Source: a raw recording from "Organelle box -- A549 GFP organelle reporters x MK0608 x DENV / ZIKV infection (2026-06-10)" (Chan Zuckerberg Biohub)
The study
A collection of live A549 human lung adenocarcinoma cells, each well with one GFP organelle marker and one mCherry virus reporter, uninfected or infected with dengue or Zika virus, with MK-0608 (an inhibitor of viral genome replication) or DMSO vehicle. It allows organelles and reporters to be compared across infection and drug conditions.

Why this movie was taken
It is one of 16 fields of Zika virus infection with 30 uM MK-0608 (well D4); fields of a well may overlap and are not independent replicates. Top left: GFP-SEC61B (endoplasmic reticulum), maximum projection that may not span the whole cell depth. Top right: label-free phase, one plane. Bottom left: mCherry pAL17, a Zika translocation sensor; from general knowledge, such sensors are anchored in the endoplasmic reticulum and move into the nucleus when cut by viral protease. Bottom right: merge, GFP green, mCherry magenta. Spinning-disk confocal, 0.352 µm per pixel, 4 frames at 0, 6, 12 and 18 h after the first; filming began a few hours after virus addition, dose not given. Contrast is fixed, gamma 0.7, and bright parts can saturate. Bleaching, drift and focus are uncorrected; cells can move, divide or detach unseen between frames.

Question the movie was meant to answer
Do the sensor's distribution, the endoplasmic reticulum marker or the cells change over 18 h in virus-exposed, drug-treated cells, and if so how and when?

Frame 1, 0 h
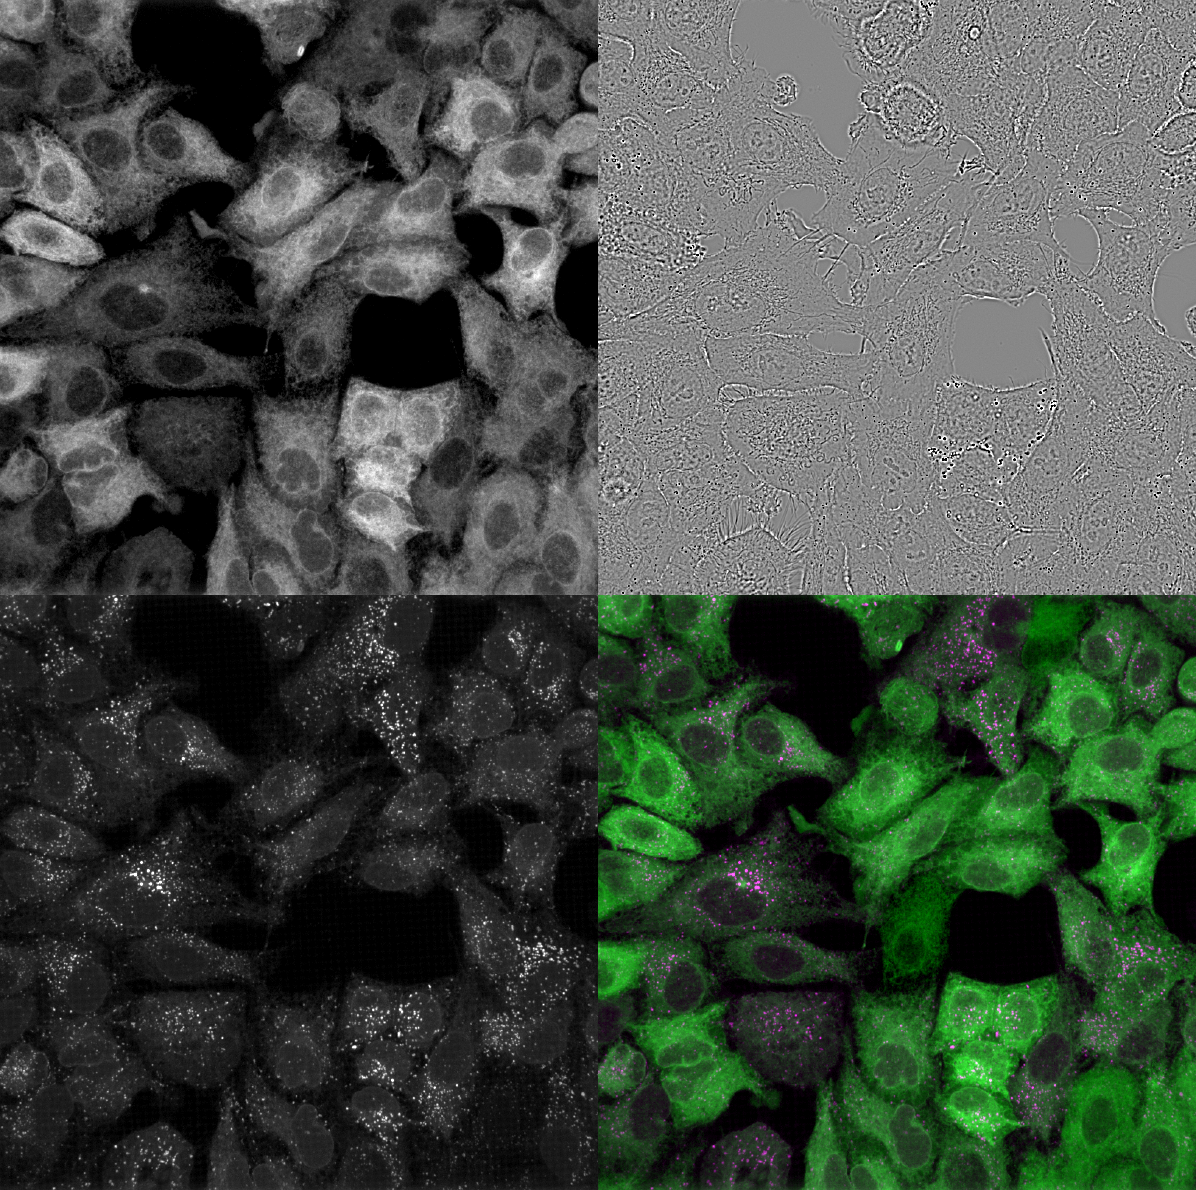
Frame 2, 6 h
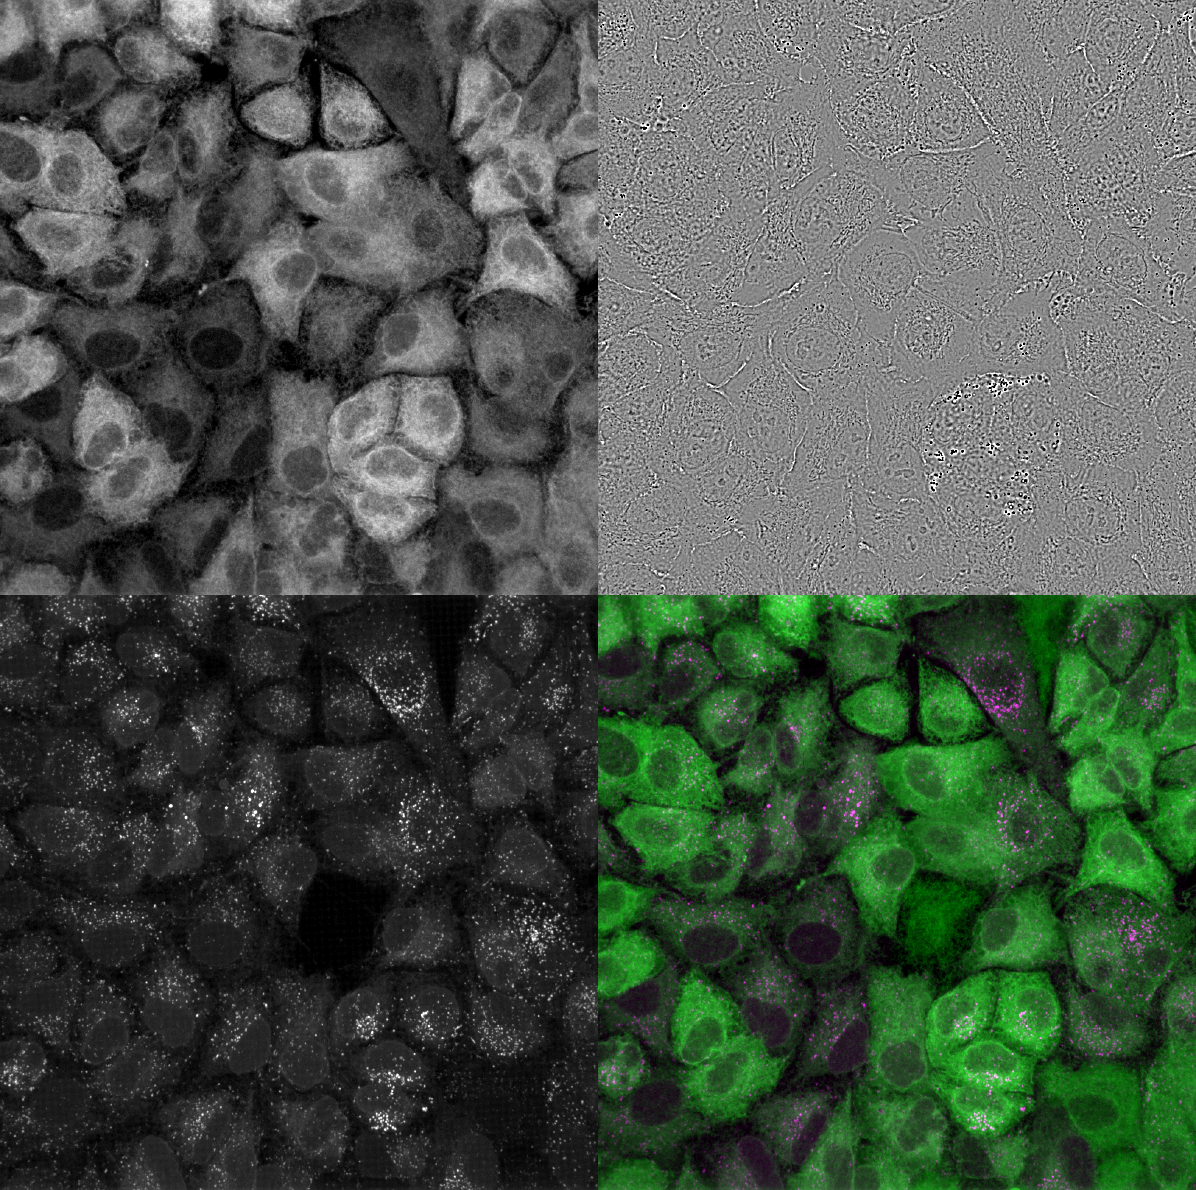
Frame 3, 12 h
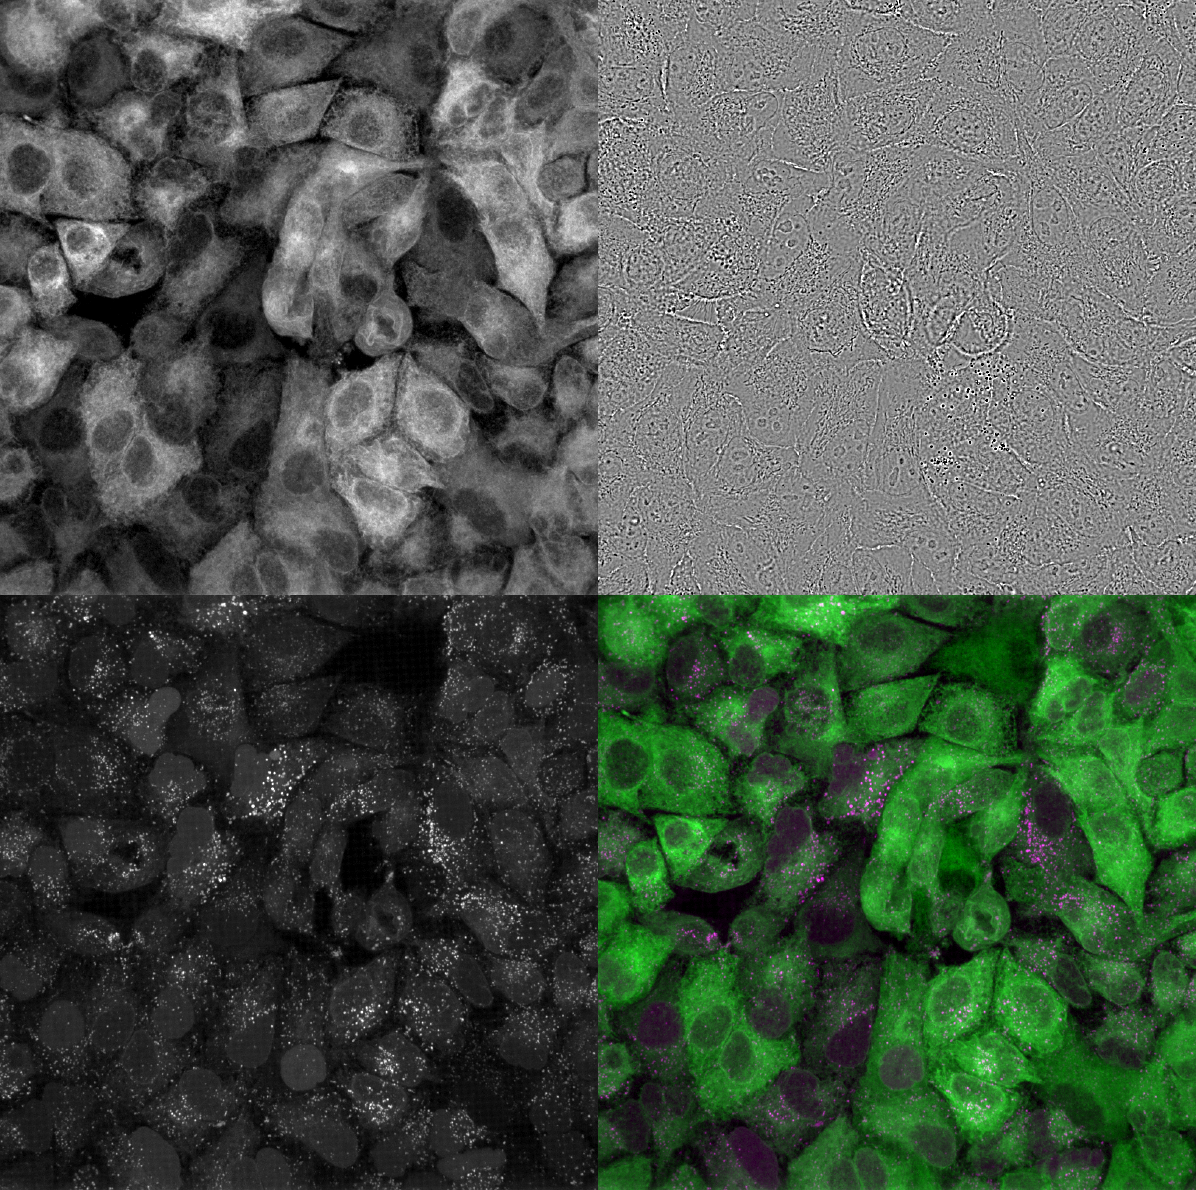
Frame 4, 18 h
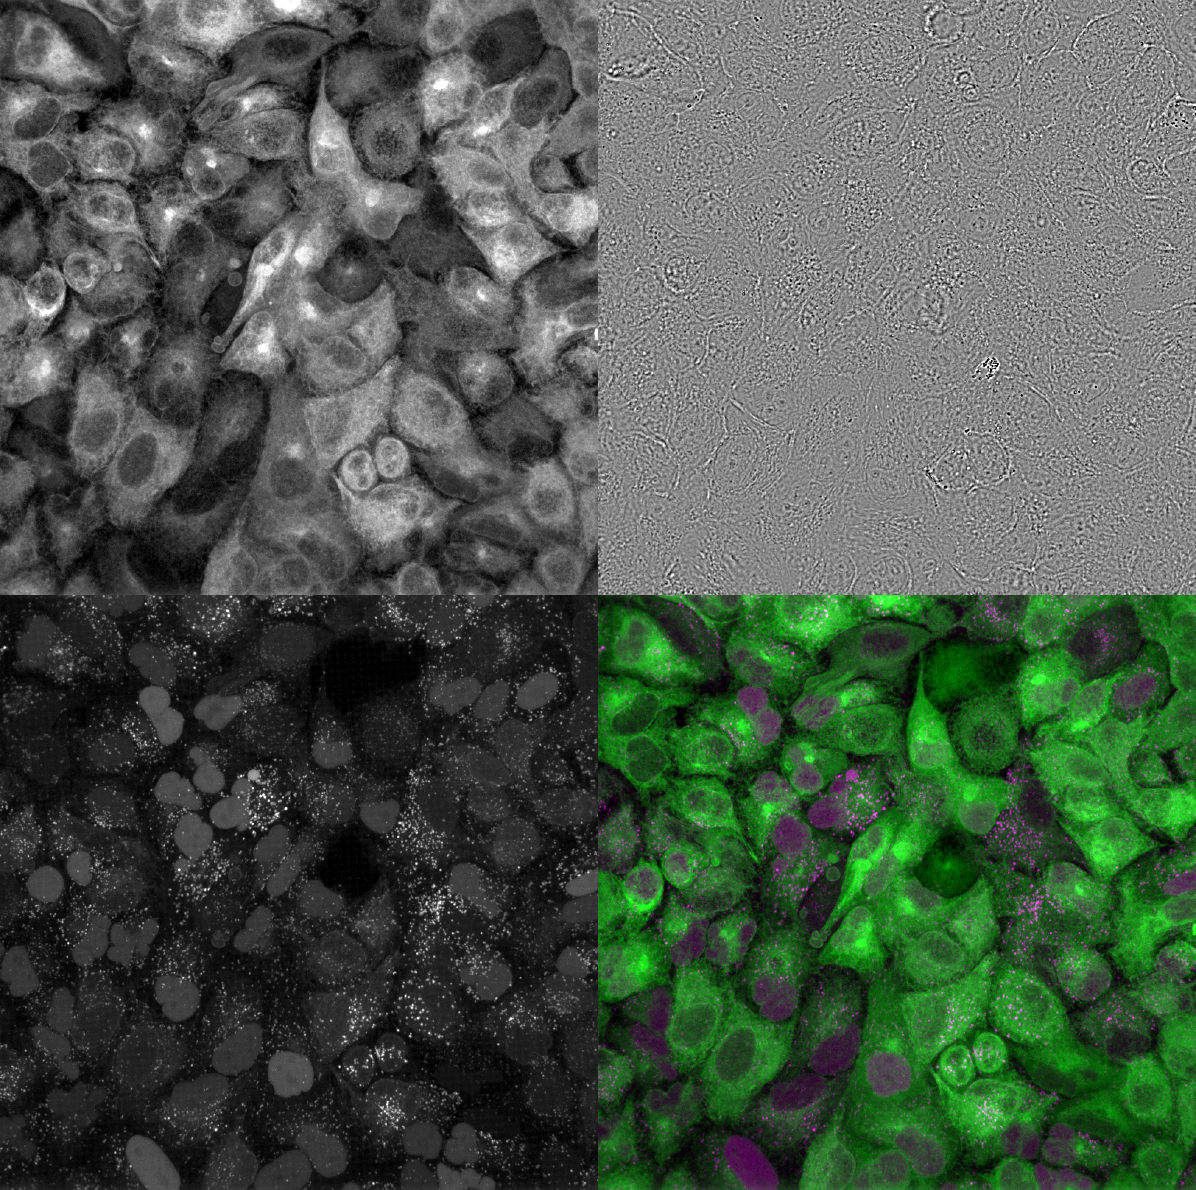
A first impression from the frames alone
Nuclear sensor release escapes MK-0608 late, as a steep rise between 12 and 18 h. The frames show few smooth mCherry-filled nuclei at 12 h and many at 18 h (about half a dozen and about 35 by the earlier notes), while neighbouring cells keep dark nuclei. Established: flaviviral NS2B-NS3 protease can cut such sensors, and MK-0608 blocks genome replication. Per the notes, uninfected wells lack filled nuclei and vehicle-treated infected wells reach a similar count about 6 h earlier. Inference: the drug delays replication past a protease threshold rather than blocking it. Loss of drug, slow conversion to the triphosphate, partial inhibition or a lower starting dose of virus could all give this curve.

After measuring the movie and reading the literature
Zika sensor signal appears later in drug-treated well
In one well of Zika-exposed lung cells given the replication blocker MK-0608, a sensor of viral protease still filled many nuclei, but roughly 6 hours later than in the one infected well without drug; this fits ordinary partial inhibition, though with one well each the drug cannot be proved to be the cause.

What cannot be shown comes first. There is one drug-treated infected well and one vehicle infected well. Virus dose and time of drug addition are unrecorded, and viral RNA and NS3 were not measured. So a difference between wells is seen; that the drug caused it is inferred.

The sensor fills the nucleus when viral protease cuts it loose. The first reader's observation is right: filled objects in the main field number 2, 4, 10 and 35 at 0, 6, 12 and 18 h, and 3, 4, 11 and 34 in a second field of the same well. Two uninfected fields stay at 0–7 with no rise. Outlines were checked by eye: most at 18 h are filled nuclei, but roughly half at 12 h are not clean ones, so the true 12 h number is uncertain. A strict version gives 0 in all eight uninfected frames, and 0/0/1/10 and 0/0/3/18 with drug. Across five other settings the main rise with drug is always at 12–18 h.

The vehicle well makes its step about one frame earlier: 12 and 14 objects at 6 h, 29 and 29 at 12 h, 37 and 37 at 18 h. One loose setting, with a high error floor, puts one vehicle field's rise earlier still. The step is therefore equally steep without drug, and "escape" is not needed.

Compact bright clusters of the ER marker follow the same order: 21 and 26 by 6 h in vehicle, 20 and 19 only at 18 h with drug, 0–5 in uninfected fields. This threshold was picked after viewing; weaker ER measures did not separate wells. Such clusters are known Zika replication compartments (PMC10754076).

Partial inhibition is the best explanation, about 0.65. In Vero cells the compound lowers Zika RNA 1.7 log10 at 22 µM and 3.9 log10 at 45 µM or more (PMC4862633), so residual growth at 30 µM is expected if A549 cells respond alike. Unequal virus delivery or cell state is the main rival, about 0.25. A pure delay is not established: brightest nuclei at 18 h are fewer with drug (16 and 25 against 33 and 32), and cytoplasmic signal falls clearly only in vehicle.

Projection can lay puncta over nuclei and probably feeds the error floor, but acts in uninfected wells too; it does not explain a rise limited to infected wells.

The record reports none of this. The same kind of sensor in A549 is published, with release from 9.5 h (PMC5850402). What is left as new is one well's timing at one dose: a useful potency check, not a mechanism.

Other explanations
(a) Unequal virus delivery or cell state between the two wells, with little drug effect: about 0.25. For: one well per arm; D4 fields become more confluent (cell-free area at 18 h 0.1–0.3% v. 1.6–4.0% in C4), though that may also result from less virus damage. Neither excluded nor shown.
(b) Late escape proper (drug loss, slow activation, resistance): about 0.05. The vehicle well has an equally steep step, so sudden failure of a block is not needed; untested.
(c) Second-round infection as the main source of late nuclei: about 0.03; untested, cells were not tracked.
(d) Translation of incoming genomes alone, without replication: <0.02; ER clusters rise as well, but replication was not measured.
(e) Sensor release by stress or drug toxicity: <0.02; uninfected drug-treated field shows no rise (0/6/2/2; strict 0/0/0/0).
(f) Imaging artefact: <0.02. The GFP panel is a maximum projection; the projection state of the mCherry panel is not stated. Projection can lay puncta over nuclei and make cells look filled, and probably contributes to the 0–7 floor, but it applies to uninfected wells too. Downsizing, gamma and focus likewise cannot fill some nuclei beside dark neighbours; focus may alter individual counts. Bleaching would lower signal.

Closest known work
PMC4862633 (passages opened), nearest for the drug: same compound and virus, dose-dependent and incomplete inhibition near 22 µM, activity kept if added up to about 10 h. Differs: Vero cells, bulk RNA, no sensor.
PMC5850402 (passages opened), nearest for the assay: Zika protease sensor in A549, nuclear from about 9.5 h at MOI 10, none in mock, no translocation with inactive protease; antiviral screening named as a future use. Differs: no drug result in the passages read.
PMC9640912 (passages opened): ER-anchored dengue sensor in U2OS, release from about 8 h, half-maximum about 14 h, ER signal rises. Differs: dengue, no MK-0608 in passages read.
PMC10754076 (passages opened): Zika ER clusters merge into perinuclear compartments. Differs: no MK-0608 in passages read.
Not opened, search abstract only: PMC12336820, PMC11614287, PMC6300258, PMC10766649.
Left as new: only the sensor timing at this dose in A549, in one well.

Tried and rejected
Fixed-brightness detector missed dim nuclei and took clusters of puncta; replaced, same timing (12–18 h: 4→24, 4→22 in D4; 6–12 h: 0→22, 10→24 in C4). Loosest setting of the new detector rejected because uninfected counts reach 8–18; under it C4_11 rises mainly at 0–6 h. ER threshold 150 did not separate wells (uninfected DMSO 34–55). Local ER contrast (>1.8) was only weakly raised in D4 at 18 h (2.79→3.55%, 2.14→3.17%), below its own 0 h values (5.17, 4.06%), so it gives no support. Median red in cells falls in C4_11 (42.6→26.3) and C4_4 (47.0→40.4) but barely in D4 (49.3→51.6, 44.8→42.6): full cytoplasmic loss had not occurred with drug by 18 h. Phase SD falls in D4 at 18 h (34→28, 27→22), a possible focus change. Field overlap within wells: peaks 0.30–0.39, against 0.29–0.40 between wells and 1.0 for a synthetic overlap, so none detected. No tracking (6-h frames) and no trustworthy total-cell count. D4 fields 3 and 7 and the second uninfected fields not opened (limit five).

